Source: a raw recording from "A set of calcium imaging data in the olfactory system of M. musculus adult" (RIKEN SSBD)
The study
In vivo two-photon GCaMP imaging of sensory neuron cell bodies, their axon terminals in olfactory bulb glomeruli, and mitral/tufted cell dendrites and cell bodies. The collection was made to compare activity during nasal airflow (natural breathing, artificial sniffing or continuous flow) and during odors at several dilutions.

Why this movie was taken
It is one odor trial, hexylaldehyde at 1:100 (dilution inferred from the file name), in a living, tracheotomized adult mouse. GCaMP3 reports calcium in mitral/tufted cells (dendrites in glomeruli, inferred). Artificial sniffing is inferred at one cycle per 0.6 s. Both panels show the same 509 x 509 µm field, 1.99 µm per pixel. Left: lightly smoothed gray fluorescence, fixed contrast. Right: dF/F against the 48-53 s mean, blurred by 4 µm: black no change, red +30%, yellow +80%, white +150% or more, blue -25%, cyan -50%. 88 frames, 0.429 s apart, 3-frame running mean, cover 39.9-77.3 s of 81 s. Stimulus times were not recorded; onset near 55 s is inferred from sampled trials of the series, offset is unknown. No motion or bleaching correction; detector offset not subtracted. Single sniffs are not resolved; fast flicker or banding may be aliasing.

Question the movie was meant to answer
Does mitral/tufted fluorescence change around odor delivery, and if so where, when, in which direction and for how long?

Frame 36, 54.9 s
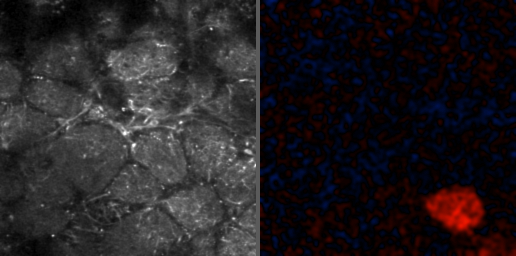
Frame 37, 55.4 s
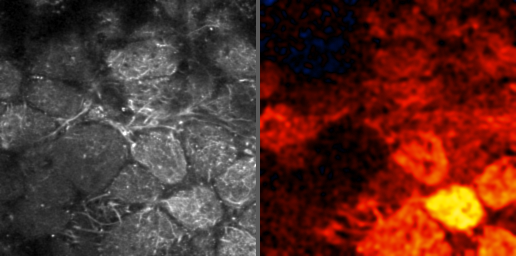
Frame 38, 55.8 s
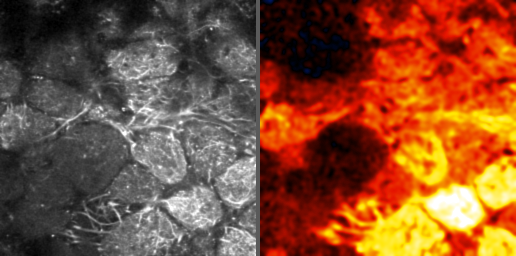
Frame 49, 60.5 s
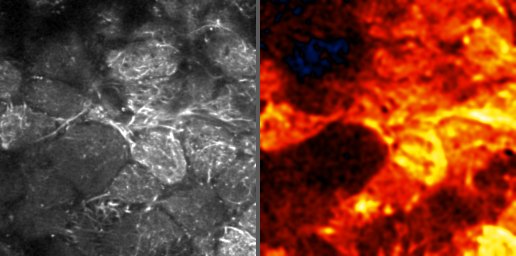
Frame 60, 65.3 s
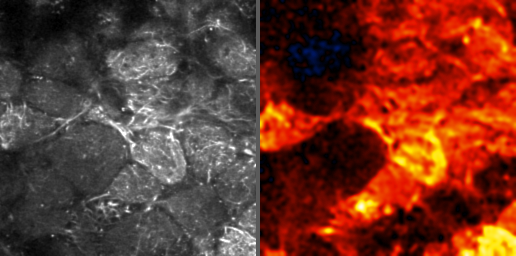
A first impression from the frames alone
Silenced glomeruli return in mirrored order: last to collapse is first to come back. Seen: the leader and edge glomerulus have largely collapsed at 58.0-58.8 s, while the large neighbor is still strongly raised at 58.0 s and falls by about 60 s. Later the large one returns first (clear by 73.9 s), the edge one follows (75.2-76.0 s), and the leader has not returned by 77.3 s. Inference: if sensory axons or tufts fail above a receptor-specific effective odor level, rising odor should silence the most sensitive channel first and thinning odor should free it last. This nested order goes beyond the notes' point that the same glomeruli return. It predicts that the leader, first to respond, returns after this movie ends. The corner glomerulus rose early yet stayed on, so onset rank alone does not predict collapse.

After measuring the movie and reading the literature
Two smell-silenced glomeruli wake in reverse order
In one mouse's smell centre, three neighbouring glomeruli went quiet within seconds of a strong odor, and in three of three trials the one that faded last was the first to light up again afterwards while the first to respond stayed dark to the end of the movie, but the rest of the field did not follow this rule.

What could not be tested comes first. Sensory input and odor level were not recorded, no weaker dilution was available, and the movie stops before any return of the leader. The one test of a general rule that I could run came out against it.

Under strong hexylaldehyde most of this olfactory bulb field brightens from about 55 s. Three adjoining glomeruli at lower right then lose nearly all their signal during the odor. In the main movie the leader falls to a quarter of its peak at 57.9 s, the edge glomerulus at 58.2 s and the large neighbor at 59.2 s. After the inferred odor end near 67.5 s, the large one rises again at 72.9 s and the edge one at 74.3 s, while the leader is still dark at 77.3 s. The late rises are far above pre-odor wander. The first reader's observation is therefore there.

It repeats in 3 of 3 trials of the same field, with limits. Leader and edge collapse within less than a frame of each other over the middle of the fall. Edge and large swap places below a fifth of peak, in two trials at 15% and in all three at 10%. In trial 4 the return order reverses at the most lenient thresholds. Smoothing cannot create the 1.4-1.6 s return gaps; the excerpt's end does hide whether the leader returns.

Across data-driven regions, collapse and return times show no consistent relation (tau 0.0, -0.33, +0.33). A left-edge region collapses late and never returns in 3 of 3 trials, and an upper-left glomerulus falls late and returns late. Those regions are imperfect anatomically, but the rule cannot be extended beyond the three glomeruli counted.

Silencing above a channel-specific odor level, released as odor clears, is the account I favour, at about 40%. It fits the half-rise, collapse and return order and the delays after offset. Trial 4 is mixed: the large glomerulus collapses earliest and both returns are latest, yet the leader's rise is later and smaller. A bulb OFF response (PMC13066794), recovery from ordinary adaptation (PMC4585128) and coincidence among selected glomeruli all remain open.

The nearest paper opened is a review predicting that the most sensitive glomeruli fire only briefly at saturating odor (PMC8369031). What is left as new is narrow: one pair of glomeruli returning in the reverse of their collapse order, stereotyped over three trials. The source paper was not available and may show it. Lower dilutions, terminal imaging with an odor trace, and frames past 77.3 s would decide.

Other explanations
1. Bulb-circuit OFF response or release from inhibition, about 25%. For: inverted post-odor activity in mouse mitral/tufted glomeruli is attributed to this as a suggestion (PMC13066794). Against: the delay after offset differs between the glomeruli and shifts about 1.5 s between trials. Not excluded; input was not imaged.
2. Ordinary adaptation recovering more slowly where drive was stronger, with residual odor driving the return, about 20%. For: peripheral habituation is documented (PMC4585128). Against: needs residual odor, unmeasured. It gives the same order as the leading account and is hard to separate from it.
3. Three unrelated time courses that happen to mirror, about 13%. For: only one pair returns (a 1-in-2 chance order), the glomeruli were chosen after looking, and the field-wide test is negative. Against: stereotyped in 3/3, but repeats in one field show stereotypy, not a rule.
4. Artefact, about 2%. Drift, saturation and repeats excluded; neighbouring glomeruli move in opposite directions.

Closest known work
Passages opened, not whole papers.
- Nearest: PMC8369031 (review). Same: predicts that the most sensitive glomeruli respond extremely transiently at saturating odor as their sensory neurons go silent, and notes that in vivo calcium imaging of sensory terminals mostly does not show it. Differs: no return order after odor seen.
- PMC13066794. Same: post-odor activity of mitral/tufted glomeruli, anticorrelated with ON. Differs: no link between collapse time and return time seen.
- PMC7198493. Same: depolarization-induced silencing of sensory neurons, chiefly without OMP. Differs: single cells, no glomerular order.
- PMC8059884. Same: input to mitral/tufted cells adapts more at the highest concentration. Differs: 4 s odor, no return order seen.
- PMC4585128. Same: peripheral habituation. Differs: tested with later pulses.
- PMC4219419, PMC3578271. Same: OFF responses exist. Differ: not tied to earlier collapse.
- PMC8474650. Supports bulb adaptation; differs: no return order seen.
- PMC3610170: apparent offset responses from sniff bursts in awake mice; artificial sniffing here makes this unlikely.
Left as new: a stereotyped large-then-edge return opposite to their collapse, in one field.

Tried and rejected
- Field-wide mirrored rule: not supported. An earlier pixelwise correlation was negative (rho -0.70, -0.50, -0.49), but pixels within a glomerulus are not independent and a few large areas dominate it, so I give it no weight.
- A fourth step from the right-hand neuropil patch (collapse about 60-61 s, rise from 69.6-70.4 s): chosen by eye; its ROI overlaps a region whose return follows collapse in the right direction, but the left-edge and left2 regions go the other way.
- Any-threshold order: rejected. Edge and large reverse at 15% (2/3) and 10% (3/3) of peak; trial 4 return reverses at trough +0.03 and +0.05 and by the 5-SD criterion (73.86 v 74.29 s). With return at half of each one's own late maximum, trial 4 differs by only 0.24 s, and that maximum is cut off by the movie end.
- Processing: the 3-frame mean blurs all glomeruli alike and cannot create return gaps of 1.4-1.6 s, but leader-edge gaps under 0.43 s are not resolved. dF/F scaling does not alter fraction-of-peak order but does affect absolute levels. The excerpt ends at 77.3 of 81 s, which alone could hide a leader return.
- Drift, saturation, repeated frames, colour scale: too small or consistent between panels.

